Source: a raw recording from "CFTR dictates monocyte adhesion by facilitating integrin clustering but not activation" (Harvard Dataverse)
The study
The authors ask how the chloride channel CFTR, mutated in cystic fibrosis, affects monocyte adhesion and the integrins involved. Flow-chamber recordings were made on three experiment days, with or without the chemokine CCL2 and with 0, 10 or 50 uM CFTR inhibitor.

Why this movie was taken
It is one field of the CCL2 plus 50 uM inhibitor condition, recorded 2022-09-15. The monocytes' source is not recorded for this assay (other folders use human blood monocytes). The paper describes a chamber coated with P-selectin and ICAM-1. Greyscale is transmitted light with DIC-like relief; nothing is fluorescent, so integrins cannot be seen. Dark bands at top and bottom appear to be the channel walls. Flow runs right to left (inferred from motion). About 0.97 um per pixel (inferred); 200 frames, 0.3 s apart, 0 to 59.7 s, every third raw frame, without registration or shading correction. Inhibitor identity and timing, shear stress and time since perfusion began are unknown; no addition during the movie is recorded. 'Rolling' names the assay, not each cell's behaviour. Cell density differs between fields.

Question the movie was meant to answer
How do monocytes treated with CFTR inhibitor and CCL2 move on, or attach to, the coated surface under flow?

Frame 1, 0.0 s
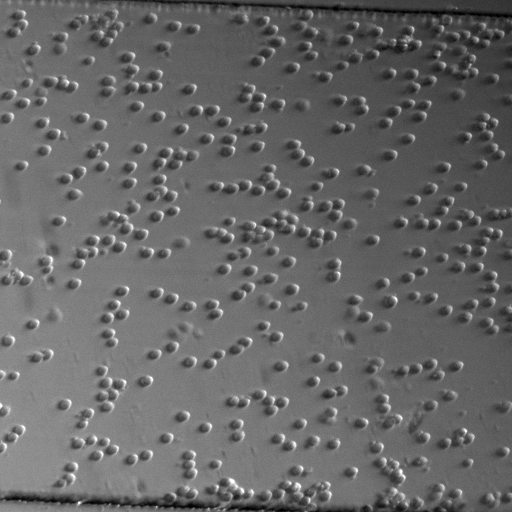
This flow chamber imitates an inflamed vessel wall. In other work, monocytes are caught when PSGL-1 on their microvilli binds P-selectin; these bonds form and break quickly, so the cell rolls. CCL2, acting through its receptor CCR2, then signals inside the cell to switch β2 integrins such as LFA-1 and Mac-1 to higher affinity, and their binding to ICAM-1 can stop the cell against the drag of flow. CFTR carries chloride and bicarbonate, and the experiment asks whether blocking it shifts the balance between rolling, arrest and release. How a channel block would reach the integrins is not something this movie can show.

Here several hundred cells already lie at the coated surface, sharing one sharp focal plane, so accumulation began before the recording. Most are compact and round, without obvious spreading or a leading edge, as expected of cells that are rolling or only recently attached. Many sit in short strings and clumps, perhaps because bound cells slow or catch later arrivals, though aggregates could also have arrived intact. A few blurred cells lie out of this plane; they may be in the stream or on another surface, and only their motion will tell. One frame cannot separate rolling from firm arrest; displacement along the flow will, and an inhibitor effect needs the untreated fields for comparison.

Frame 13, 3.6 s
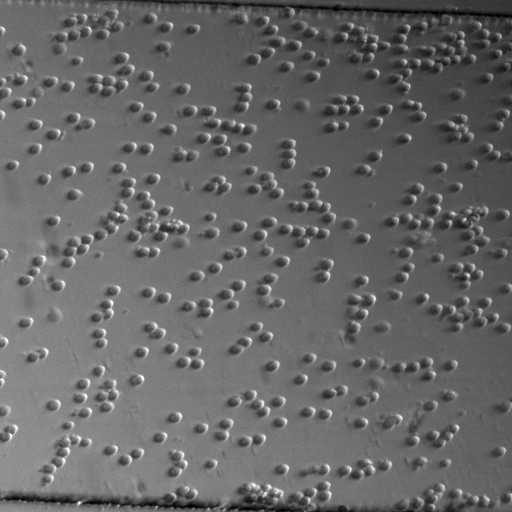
Most monocytes are rolling, not arrested. Single cells, still round, creep downstream by roughly 4 to 15 µm over this interval, typically a little over 2 µm/s, as expected if selectin bonds form at the front of each cell while others break at its rear. About one in six, some beside moving cells, do not measurably move. Perhaps enough of their integrins hold ICAM-1 to stop them, but 3.6 s cannot separate firm arrest from a pause.

Clumps behave differently. One crosses mid-channel at about 30 µm/s on average, faster in bursts. Others travel along the lower wall, passing the slow single cells and leaving most behind, and one of these is gone between 1.2 and 1.5 s. A clump probably reaches into faster fluid and feels more drag with fewer cells touching the coating; brief bonds to cells already there may help carry it. This favours clumps as moving units over purely local build-up.

Several blurred cells stay in place, so these are not in the free stream; they may lie on another surface.

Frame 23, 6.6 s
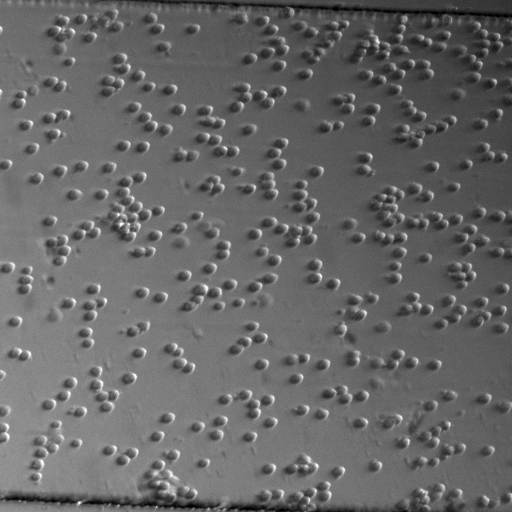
The monocyte clumps collect slower rollers and are braked by them. One mid-channel clump catches a string of slow cells just downstream. It lurches forward by about 25 µm at 4.2–4.5 s, but moves at only about 8 µm/s by the end as they pack into one dense mass. The slow cells probably add selectin bonds to the coating, while cell-cell bonds may hold the mass together; simple jamming could also explain the braking. Clumps therefore do grow at the surface as well as travel, qualifying my earlier emphasis. Another, along the lower wall, still averages about 30 µm/s and leaves a motionless pair behind.

Most single cells keep rolling, typically at about 2 µm/s, with no general slowdown. Several isolated cells and pairs stay put while similar neighbours advance by a cell diameter or so. This strengthens the case for arrest in a minority, perhaps through integrin–ICAM-1 bonds. They remain round, so any arrest has not yet led to visible spreading.

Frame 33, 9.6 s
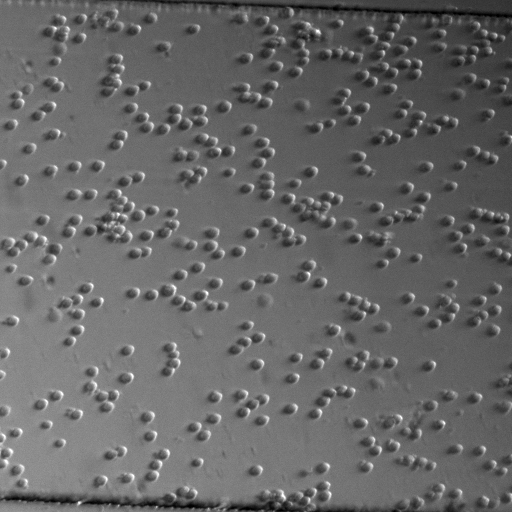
Monocyte adhesion here fails as well as forms. Near the lower wall, the large moving clump travels another 70 µm or so, pauses at 7.8–8.4 s, blurs as if lifting off the coating, and is gone by 9.0 s. It leaves two of its cells on the coating, which creep a little and by 9.6 s have almost stopped. Probably their own bonds held when contacts within the clump gave way. A smaller clump upstream and an isolated pair also blur and leave their places. Probably too few bonds held them against drag; bumping by passing clumps is another possibility. Where they went cannot be followed, so re-attachment downstream remains possible.

In mid-channel the dense mass formed earlier now creeps at about 3 µm/s, no faster than single cells, so its braking persists. A second clump advances about 70 µm and packs against slower cells, repeating the collection process.

Most singles still roll, at roughly 1–5 µm/s. Individual round cells near the upper wall and in mid-channel do not measurably move while neighbours pass, which fits integrin–ICAM-1 arrest but does not identify the bond.

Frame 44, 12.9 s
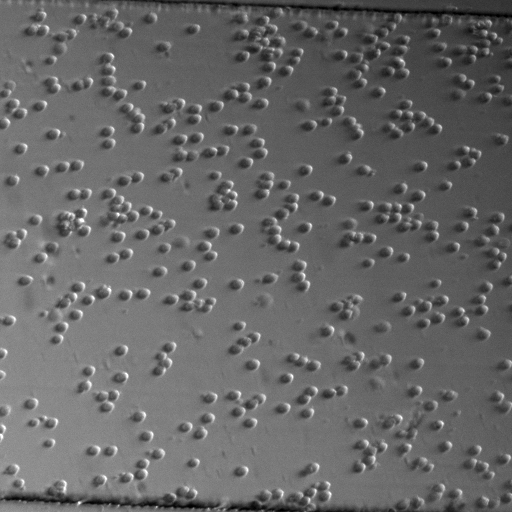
The clumps turn out to be temporary assemblies: the coating holds some of their monocytes back while drag tears the rest free. The dense mid-channel mass splits just after 10 s. Its compact part surges downstream at roughly 30 µm/s, then slows to a creep by 11.7 s, while a looser group stays behind at rolling speed. So the braking I described as persistent was only a pause.

The second clump also moves in bursts. It stalls at about 10.8–11.7 s beside a short row of slow cells, then jumps about 30 µm within 0.6 s and slows again, leaving that row in place. Attachments to the coating or to neighbouring cells probably fail together once a few give way, and new ones form downstream; release from simple jamming could look similar.

Most singles still roll, at about 1–4 µm/s. Several isolated round cells near the upper wall remain in place, strengthening the case for arrest in a minority, though the bond remains unidentified.

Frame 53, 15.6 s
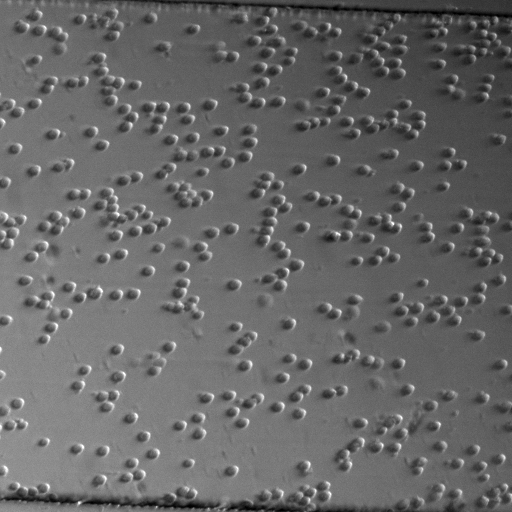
The monocyte clumps keep thinning out as drag advances some cells and the coating retains others. The compact mid-channel mass, with overlapping cells that suggest stacking, creeps until about 13.8 s, then draws out along the flow. By 15.6 s its leading cells have caught a small group near the downstream edge of the field, while five or six trail behind, spaced apart. Cells touching the coating are probably held by their own bonds, while those on top have only cell-cell contacts. The second clump surges about 20 µm between 13.2 and 14.4 s, slows, then loosens, repeating its stop-and-go cycle.

Near the upper wall, part of a dense cluster lets go after 14.4 s. It streaks downstream by about 80 µm between 14.7 and 15.0 s, far faster than the clumps followed so far, so it has probably lost the coating altogether. A few neighbours remain in place or creep.

Singles still roll at about 1–4 µm/s, and several isolated round cells again do not move, consistent with stable arrest in a minority.

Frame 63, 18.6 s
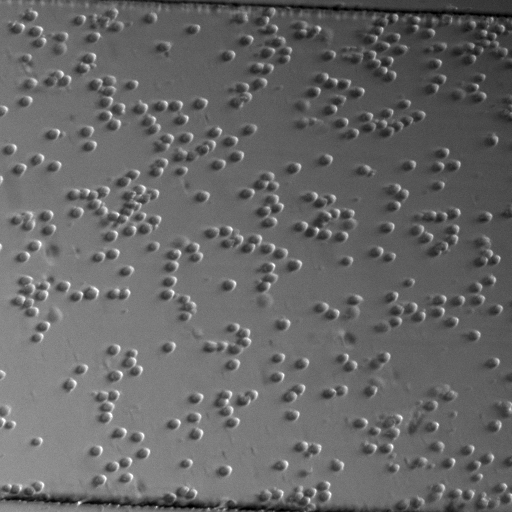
Bound monocytes now act as a barrier that catches faster clumps, until drag overcomes it. In mid-channel a compact clump advances about 15–20 µm in 0.6 s, shedding one trailing cell that then rolls slowly. It meets the slow group downstream and nearly stalls from 16.2 to 17.7 s. At 18.0 s several of its cells smear in the flow direction, and by 18.6 s they overlap the barrier cells. Probably the upper cells, lacking contact with the coating, ride over neighbours that remain bonded to it, which supports the stacking suggested earlier.

Closer to the lower wall, a pair leaves a loose group between 16.2 and 16.5 s, and a similar number appear about 90 µm downstream among slow cells, then slow and join them. If they are the same cells, release can be followed by recapture within a fraction of a second.

Most singles roll at about 1–4 µm/s. One, toward the upstream end, slows from rolling to a near stop by about 17 s without touching a clump, so arrest seems to begin here as well as persist. Several isolated cells near the upper wall have still not moved or visibly spread.

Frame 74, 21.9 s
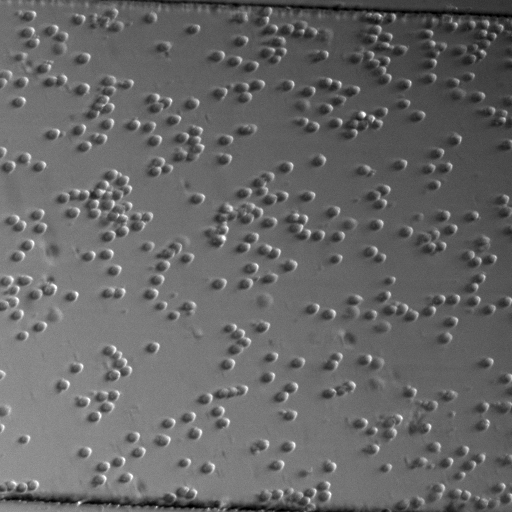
The coating is now regaining control of one clump while another breaks away. In mid-channel, the monocytes that had ridden over the barrier spread along and beside it. The mass overlaps less and creeps slowly, probably because more of its cells now touch the coating and share the drag.

The second clump does the opposite. It creeps until about 20.4 s, then its overlapping upper part surges roughly 80 µm by 21.9 s and runs into slower cells. A row of its former neighbours stays behind at rolling speed. This again fits poorly anchored upper cells being stripped from bonded ones.

Nearer the upper wall, a string of rollers packs together behind slower cells, and one now looks brighter, probably lifted out of the focal plane. Stacks can therefore form by such crowding at the surface.

Most singles roll at about 1–4 µm/s. Several isolated cells near the upper wall and in mid-channel remain fixed and round, but arrest can be undone: toward the lower half, one cell fixed until about 19 s starts rolling at about 3 µm/s as two fast cells run up against it and pass. The collision probably broke enough of its bonds.

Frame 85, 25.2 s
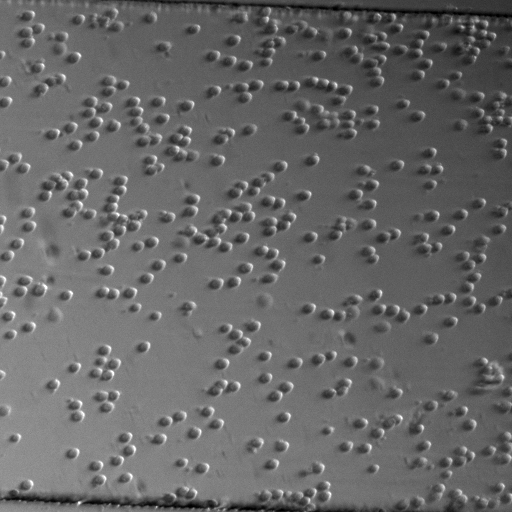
Monocyte stacks are settling back into single layers, which slows them. The hold I described on the mid-channel clump was only a pause: its leading cells pull away at about 20 µm/s until 23.1 s, heaping into a compact, bright stack. A column of neighbours stays behind, creeping at rolling speed. The stack then slows to about 5 µm/s and by 25.2 s lies mostly as separate round cells. Probably upper cells drop into gaps and form their own P-selectin bonds, though braking may itself help the pile spread.

Two stacks nearer the upper wall flatten similarly, including the one with the bright, lifted cell, which supports crowding as a reversible source of stacking. Near the upstream edge another clump appears smeared along the flow at 25.2 s, so fast arrivals continue.

Most singles roll at about 1–4 µm/s. Near the upper wall one rolls in and by about 24 s has slowed almost to a stop, perhaps a new arrest. Several isolated cells there and in mid-channel remain fixed and round, extending the evidence for stable arrest without spreading.

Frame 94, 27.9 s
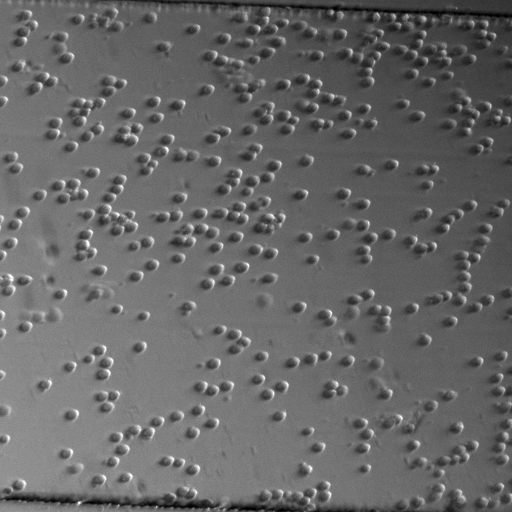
Stacking now leads to release more than settling, which qualifies my last note. Near the downstream edge, trailing monocytes crowd into a compact heap from 25.8 to 26.4 s, smear at 26.7 s, and by 27.0 s are gone from the field, leaving one cell still rolling. Probably that cell kept its bonds to the coating while its neighbours, held mainly by each other, were stripped away. A row of three, steady until about 27.0 s, bunches and by 27.9 s is smeared and defocused, as if losing the coating together; whether they are carried away is not yet clear.

Not every heap fails. Just upstream, trailing cells are swept onto a slow pair and the pile holds. A group nearer the upper wall surges at roughly 40–60 µm/s, leaving slower neighbours behind. The clump that entered upstream brakes until 26.7 s, then is gone by 27.0 s, leaving a single cell; I cannot trace the rest.

Most singles roll at about 1–4.5 µm/s. Several isolated cells near the upper wall and in mid-channel remain fixed and round, so arrest there outlasts the clumps' repeated failures.

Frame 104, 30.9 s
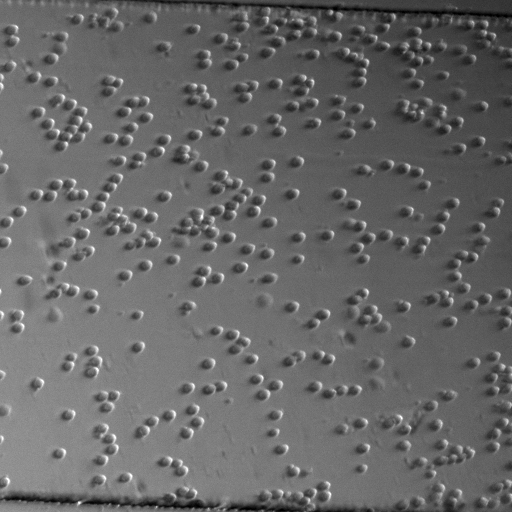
Monocytes near the coating are outlasting the heaps that pass over them, though small flat groups can be as firmly held as isolated cells. A trio in the lower half and a small group toward the upper wall barely move, and a fixed pair farther upstream holds while rollers reach and leave it; other nearby singles roll at about 1–4 µm/s. Cells within each group may be individually arrested, or one or two may anchor the rest; isolated fixed cells also hold and stay round.

Overlapping cells remain the mobile ones, but release can be brief. By 28.2 s two of the smeared row have come down about 35 µm downstream against a single roller, with the third just behind, so they were recaptured within about 0.3 s. In mid-channel, part of a heap breaks away after 28.5 s and some cells move about 25 µm to join slower ones. Between 30.3 and 30.6 s, others leave a crowded column, run some 30 µm and pile onto slow rollers.

Toward the downstream end, a heap catches a group by 30.0 s and opens into a single-layer ring. Release and settling therefore run side by side; neither dominates, which tempers my last note.

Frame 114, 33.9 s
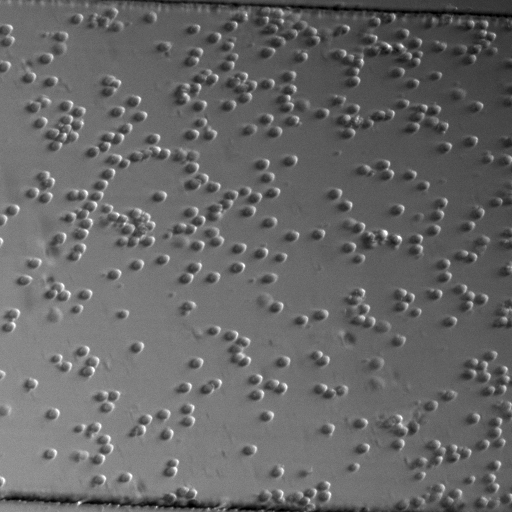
The coating and neighbouring cells are now spreading some monocyte heaps into single files while other heaps rebuild. Two mid-channel heaps draw out along the flow from 31.5 s. One becomes a curved chain about one cell wide that creeps at rolling speed, probably because more of its cells now bear on the coating. The other lengthens until about 33 s, but by 33.9 s part of it has crowded onto slow cells downstream as a compact stack, leaving separate rollers behind. Chains therefore do not guarantee stable attachment.

The downstream ring, which I took for settling, partly fills and overlaps again by 32.4 s; later arrivals or its own trailing cells could explain this. Farther upstream, a bright stack appears among slow cells by 33.0 s, probably a newly caught fast group.

Most singles roll at about 1–4.5 µm/s, and roughly a quarter of the cells that can be followed are not measurably moving, a share that includes pauses. Several isolated cells and small groups in each half of the channel remain fixed and round, so arrest persists without visible spreading.

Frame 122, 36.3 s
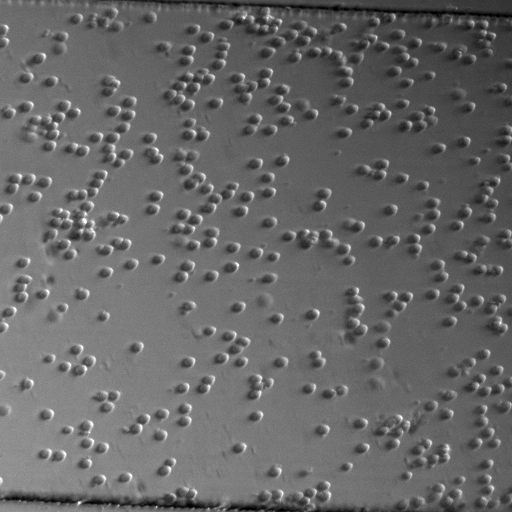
The slow monocytes are again catching heaps, and a chain I described as creeping has already failed. The downstream mid-channel heap advances in two bursts, about 20 µm by 35.1 s and nearly 30 µm between 35.4 and 36.0 s, with almost no movement between. It ends stacked on a column of slow rollers and leaves a few cells upstream. Such stop-and-go suggests that drag breaks a few contacts, the heap jumps, and it stops where it meets other bound cells or forms new bonds.

The curved chain breaks by 34.5 s: its middle cells sweep roughly 20–25 µm onto rollers downstream, leaving a pair behind. Single-file contact with the coating was therefore probably too weak, or borne by too few cells. The bright stack farther upstream jumps about 50 µm, then slows among other cells.

Most singles still roll at about 1–4.5 µm/s. Isolated cells and small groups near the downstream end remain fixed and round while these collisions continue, supporting firm arrest.

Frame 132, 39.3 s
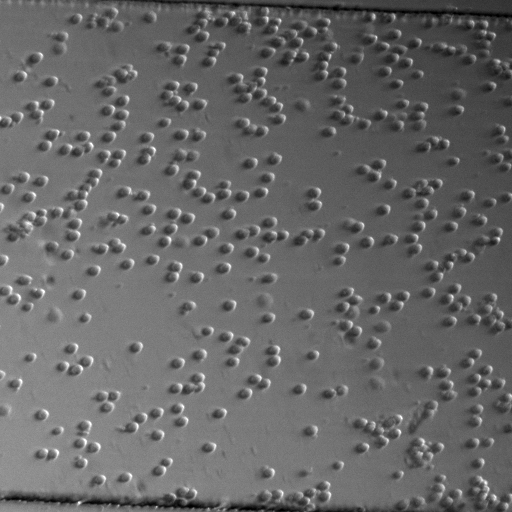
The coating spreads the mid-channel heap of monocytes, but drag soon tears it in two. The stacked cells from the last collision flatten into an almost single-layer raft by 37.8 s, with some overlap left at its lower end. The leading part then pulls away, its front advancing about 45 µm in 1.5 s and heaping up again, while a column behind it barely moves. Spreading therefore does not secure the group: cells with few bonds of their own probably leave while better-bonded neighbours stay. A thin trail of cells between the two parts suggests that cell-cell contacts are being drawn out too.

Nearer the upper wall, part of another cluster breaks away after 38.7 s, jumps about 30 µm onto a nearly stationary pair and leaves about five cells behind. Toward the lower wall upstream, a loose ring closes into a stack.

Most singles roll at about 1–4 µm/s; the fastest approach 10 µm/s, so bonding varies between cells. Several isolated cells and small groups remain fixed and round, consistent with continued firm arrest.

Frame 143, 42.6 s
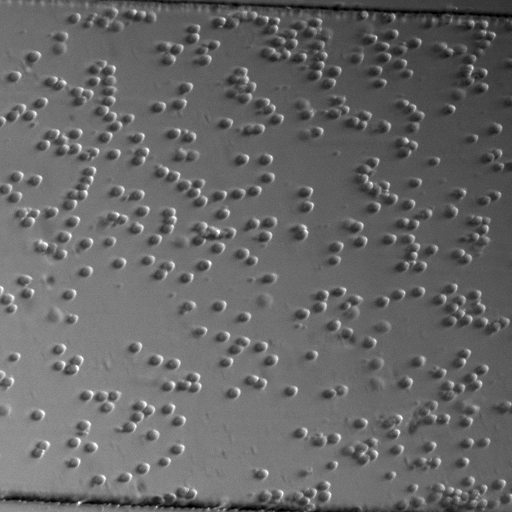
The contacts linking monocytes are failing before some cells' bonds to the coating do. The front of the torn mid-channel heap leaves the field by about 40.5 s, while the trailing cells stay behind as slow rollers, so any link I inferred from that trail did not hold.

Bound cells do not always act as a barrier. Part of the group left by the last breakaway toward the upper wall bunches by 41.4 s, travels about 60 µm in about 0.3 s, apparently past or over a column of slow rollers, and slows just downstream, perhaps by gaining selectin bonds. That column itself formed as a small heap unpacked. Conversely, a mid-channel row lying along the flow is swept onto slower cells after 40.5 s and restacks, while another heap farther upstream runs onto a slow group and opens into a curved chain.

Most singles roll at about 1–4 µm/s, the fastest near 8 µm/s. Several isolated cells and a lower trio remain fixed and round, consistent with arrest.

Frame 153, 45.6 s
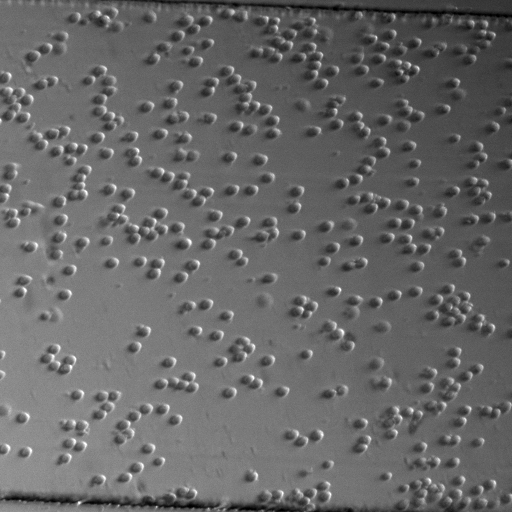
Weakly held monocytes are being stripped from their groups, and some are caught again almost at once. Toward the upper wall near the downstream end, about three bunched cells smear at 44.7 s and appear by 45.0 s on slow rollers roughly 45–50 µm downstream, where they stay. New selectin bonds, contact with bound neighbours, or both could have stopped them. Toward the lower wall, about half of a heap vanishes between 43.2 and 43.5 s, leaving three slow cells. A streak about 200 µm farther downstream may be those cells in free flow, but their identity and fate cannot be traced.

The mid-channel heap seen last time runs about 25 µm onto a column by 43.5 s, then slows and opens into a flatter raft by 45.6 s. Upstream, two loose rings close into compact groups, so spreading and crowding continue together.

Most singles roll at about 1–4.5 µm/s. Several isolated cells and the lower trio stay fixed and round while a neighbour beside the trio rolls away, supporting arrest rather than locally weak flow.

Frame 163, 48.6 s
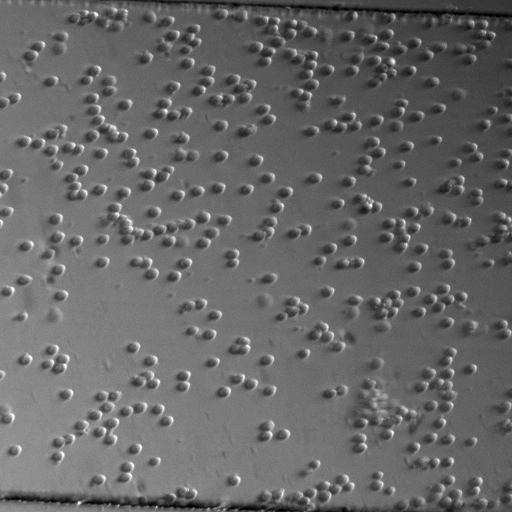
Drag and adhesion are now acting on monocyte clumps at opposite extremes. A dense clump waits near the upstream edge toward the lower wall at 47.7–48.0 s, then jumps about 110 µm by 48.6 s, leaving a few cells behind. It passes a column of slow rollers and is smeared over another slow group, whose outer cells barely shift. Probably most of its cells had little contact with the coating; whether it will be recaptured is not yet clear.

Farther toward mid-channel, a heap splits after about 47.1 s. Its front advances roughly 60 µm onto a row of rollers, while about six cells stay behind. The mid-channel raft draws out into a curved chain with slower neighbours, then restacks at its downstream end by 48.6 s, so this flattening too was temporary.

Most singles roll at about 1–4 µm/s, the fastest near 7 µm/s. Several isolated cells and one lower pair remain fixed and round, consistent with arrest without spreading.

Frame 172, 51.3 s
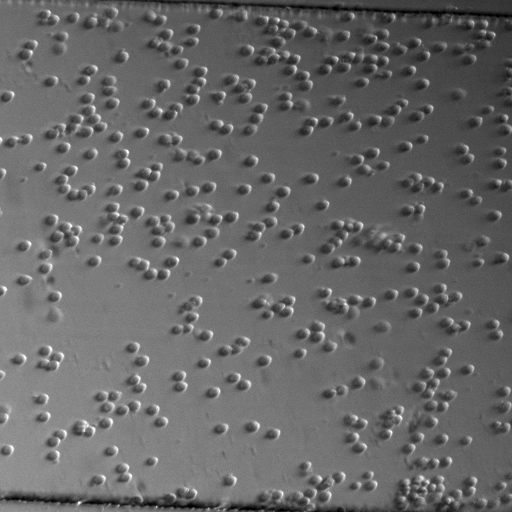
Drag is stripping heaps of monocytes away while cells bonded to the coating persist. The dense clump from my last note is braked only briefly: over the slow group near the lower wall it packs together and decelerates to roughly 30 µm/s by 49.8 s, then is gone by 50.4 s. A pair and a single cell stay behind, creeping. It probably broke loose whole, though its fate cannot be traced.

A second large clump enters along the lower wall, creeps until about 50.4 s, jumps some 45 µm by 51.0 s and opens into a flatter raft, again consistent with more cells gaining contact. In mid-channel a heap accelerates after 50.4 s and by 51.3 s smears onto slow cells about 75 µm downstream, passing a trio that hardly moves. The trio's own bonds evidently outlast that collision.

Most singles still roll at about 1–4 µm/s, the fastest near 8 µm/s. Several isolated cells and the lower pair remain fixed and round, consistent with arrest.

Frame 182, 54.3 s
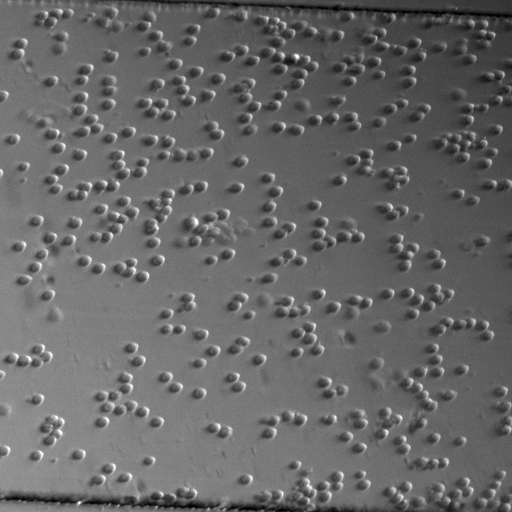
Drag is breaking the mid-channel heap of monocytes apart in steps while bonded cells stay behind. The heap packs onto slow rollers by 51.9 s, then splits after 52.2 s. About six cells remain as a creeping group, while the overlapping part moves on, nearly stalls at 53.4–53.7 s, then surges roughly 40–50 µm and smears over another slow group by 54.3 s. Probably its upper cells again have few bonds of their own to the coating.

Flattening did not secure the lower-wall raft: much of it shoots about 135 µm by 51.9 s, restacks and slows over bound cells, then is gone by 53.4 s. In contrast, a cluster entering upstream toward the upper wall opens into a flat raft and nearly stops.

An isolated cell that had been rolling in mid-channel disappears between 52.5 and 52.8 s, with nothing touching it in either frame, so release probably does not require a clump. Most singles still roll at about 1–4.5 µm/s, and several isolated cells stay fixed and round, consistent with arrest.

